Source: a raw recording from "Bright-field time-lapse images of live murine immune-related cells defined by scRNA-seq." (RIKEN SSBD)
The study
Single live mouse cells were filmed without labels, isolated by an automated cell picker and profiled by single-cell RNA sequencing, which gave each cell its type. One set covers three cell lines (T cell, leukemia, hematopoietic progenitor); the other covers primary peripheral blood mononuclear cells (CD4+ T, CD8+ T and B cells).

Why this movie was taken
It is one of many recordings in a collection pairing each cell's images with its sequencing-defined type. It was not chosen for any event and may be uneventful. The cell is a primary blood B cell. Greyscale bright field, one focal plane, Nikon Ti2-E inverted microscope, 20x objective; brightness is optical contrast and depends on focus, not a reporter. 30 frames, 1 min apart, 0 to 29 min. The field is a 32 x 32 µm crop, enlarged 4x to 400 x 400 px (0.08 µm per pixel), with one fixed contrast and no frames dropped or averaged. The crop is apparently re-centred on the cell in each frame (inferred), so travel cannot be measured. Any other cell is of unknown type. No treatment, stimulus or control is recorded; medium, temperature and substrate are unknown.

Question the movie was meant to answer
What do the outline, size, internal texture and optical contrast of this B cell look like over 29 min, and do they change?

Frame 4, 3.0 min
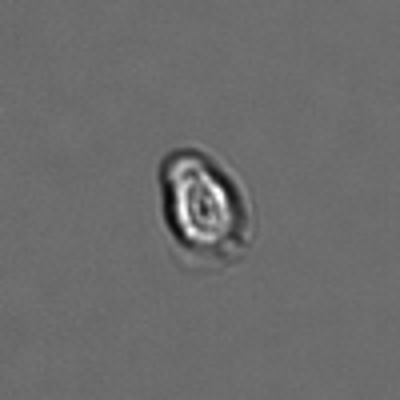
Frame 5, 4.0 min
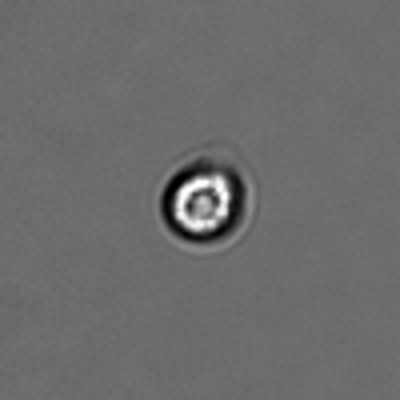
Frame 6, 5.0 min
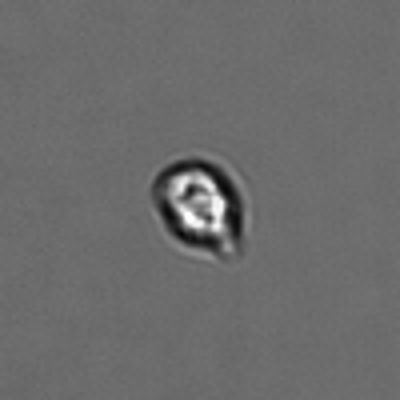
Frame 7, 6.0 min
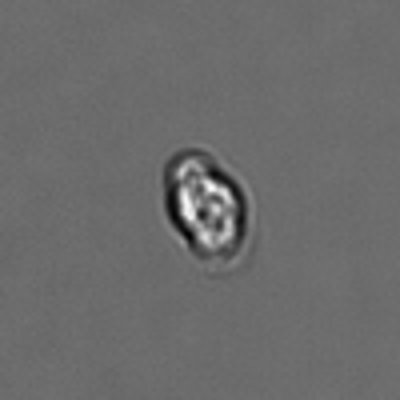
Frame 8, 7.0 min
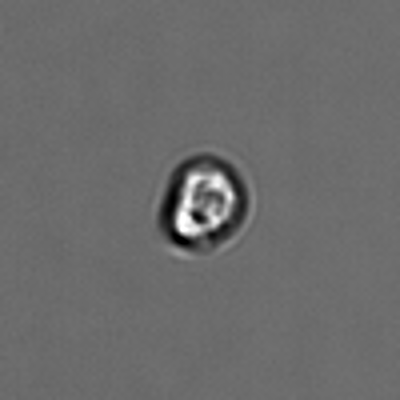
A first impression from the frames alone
A smooth trailing lobe often appears just before the cell rounds up. Seen: a knob, lobe or cap at or near the trailing end at 3, 6, 11, 15, 18 and 22 min is followed by a more compact outline within one or two frames (4, 7, 12, 16, 19-20 and 24 min). The notes describe each lobe and the shared side, but not this order. Inference: a cycle may run as front extension, rear squeeze, then collapse, with myosin contraction at the rear starting the reset. Exceptions weaken it: the lobe at 8 min leads to an angular shape, and the rounding at 28 min has no obvious lobe before it.

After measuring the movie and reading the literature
Cell lobes do not predict rounding up
In one filmed mouse B cell, rounded lobes really do come and go, but a round outline followed within two minutes after only 4 of 8 lobes, about the rate expected by chance, so the lobes give no detectable warning that the cell is about to round up.

First, what came out against the claim or could not be tested. Rounding within two minutes followed 4 of 8 blind-scored lobes, against 0.44 expected by chance. Elongated frames led to rounding equally often with a lobe (3 of 6) and without (5 of 10). Myosin, ROCK inhibition and faster imaging are not available, so mechanism is untested. All of this concerns one cell.

What is seen is a restless B cell. Five other cells stay near-round (median aspect ratio 1.04-1.08), whereas this one exceeds 1.2 in half its frames. Rounded lobes recur at 3, 6, 8, 11, 15, 18 and 22 min; shuffled, rotated frames gave the same times plus 20 min, where the cap may be a neighbour. None of the five other cells has recurrent lobes; a CD4 cell has one, with a compact outline on both sides of it.

Travel can be recovered from faint background texture in all 29 steps. By hand, 9 of 9 lobes lie upstream, but an automated outline measure gives 6 of 8 against 7 of 21 other frames (p=0.09). A near-round B cell and a CD8 cell travel at nearly the same velocity, so the motion is probably mostly shared drift, and "trailing" is not proven migratory rear. Cells do not slow around lobes, which argues against a simple tether.

The likely source of the apparent order is sampling. Aspect ratio and circularity do not correlate from one minute to the next (0.04, -0.03), while contrast does (0.83). Extreme shapes are then followed by milder ones. Only two of the named compact frames are clearly round by aspect ratio. One-minute sampling could therefore hide a real faster cycle as well as suggest a false one; re-centring cannot make lobes, and no frames were averaged.

Some results lean the other way. One circularity test gave p=0.03 with the reader's list, but 0.38 with blind scores, and aspect ratio falls after lobes before current shape is allowed for. A strong planted order was found in 100 of 100 simulations; weak coupling with so few lobes remains possible.

The nearest opened paper, PMC9090490, reports a cycle of about 100 s with uropod retraction in T cells; uropods in malignant B cells are known. The record reports none of this. Nothing is left as established new biology. Filming every 2-5 s with drift markers, with and without ROCK inhibition, would decide.

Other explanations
1. Rear myosin squeeze starts the reset (first reader), about 8%. For: lobes lie mostly upstream; a run cycle of about 100 s is known in T cells. Against: no predictive order. It needs a myosin reporter, ROCK or myosin inhibition and faster imaging, none of which exists here.
2. Shared drift sets the front-rear axis, about 35% as a contributor to lobe side. For: mean velocity of this cell (8.2 down, 1.8 right um/min) nearly matches a near-round B cell (8.3, 3.2) and the CD8 cell (7.5, 1.7); other cells drift then stop or are near zero. Against: speed is not lower around lobes (reader's list 10.1 vs 8.7 before, 9.3 vs 8.9 after; p=0.41, 0.82), as a tether would predict, and speed correlates positively with AR (0.42); the one CD4 lobe is downstream.
3. Second object or out-of-focus material, about 60% for the cap at 20 min and perhaps the pale cap at 22 min; unlikely for 3, 6, 11 and 15. For: about 5 um wide, contrast opposite to the cell, absent at 19 min; overlapping neighbours occur in plate5_50. Against: it advances with the cell at 20-22 min, so an attached lobe remains possible.
4. Focus drift makes the lobes, under 5%. Contrast falls gradually and would not make separate knobs, but it changes outline scoring late in the movie.

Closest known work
Nearest: PMC9090490 (opened at passages), primary mouse CD8 T cells in 3D matrix. Same: shape cycle with uropod retraction during migration. Differs: T cells, lattice light-sheet, 3D gel, period about 100 s, front-widening with uropod retraction rather than lobe then rounding.
PMC9763939 (opened at passages): human B-cell leukaemia/lymphoma lines under agarose. Same: B-lineage uropods; ROCK inhibition gives elongated cells, attributed to failed trailing-edge de-adhesion. Differs: malignant, confined; no lobe-to-round timing in the passages read.
PMC7010256 (opened at passages): CLL cells spherical or polarised with a uropod, filmed every 110 s. Differs: no lobe-to-round order in the passages read.
Abstract openings only: PMC2808253 (T cells without microtubules lose stable uropods and often bleb), PMC11068741 (monocyte movement correlates with rear myosin contraction).
Left as new: nothing established; the order is unsupported.

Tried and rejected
Tests that could not be run: myosin or ROCK perturbation, seconds-scale imaging, an independent blind scorer, an independent drift marker, a second lobed B cell. Tighter contours (0.35, 0.45) broke up the outline; the 0.25 contour still merges the cap at 20 min and misses part of the cell at 21 min. First registration used too small a search range; widening it gave all 29. A check on nearly stationary plate5_17 gave 0.5 um/min. Round shadows at 22-29 min map to two positions fixed with the background, read by eye; the automatic minimum missed them at 25 and 27 min. If the pattern belongs to the optics, cell motion and dish motion are not separated. A liberal list of 11 lobes showed less rounding than chance (0.36 vs 0.44). An earlier draft said no other movie had a comparable lobe; viewing the skipped frames found one in the CD4 cell.

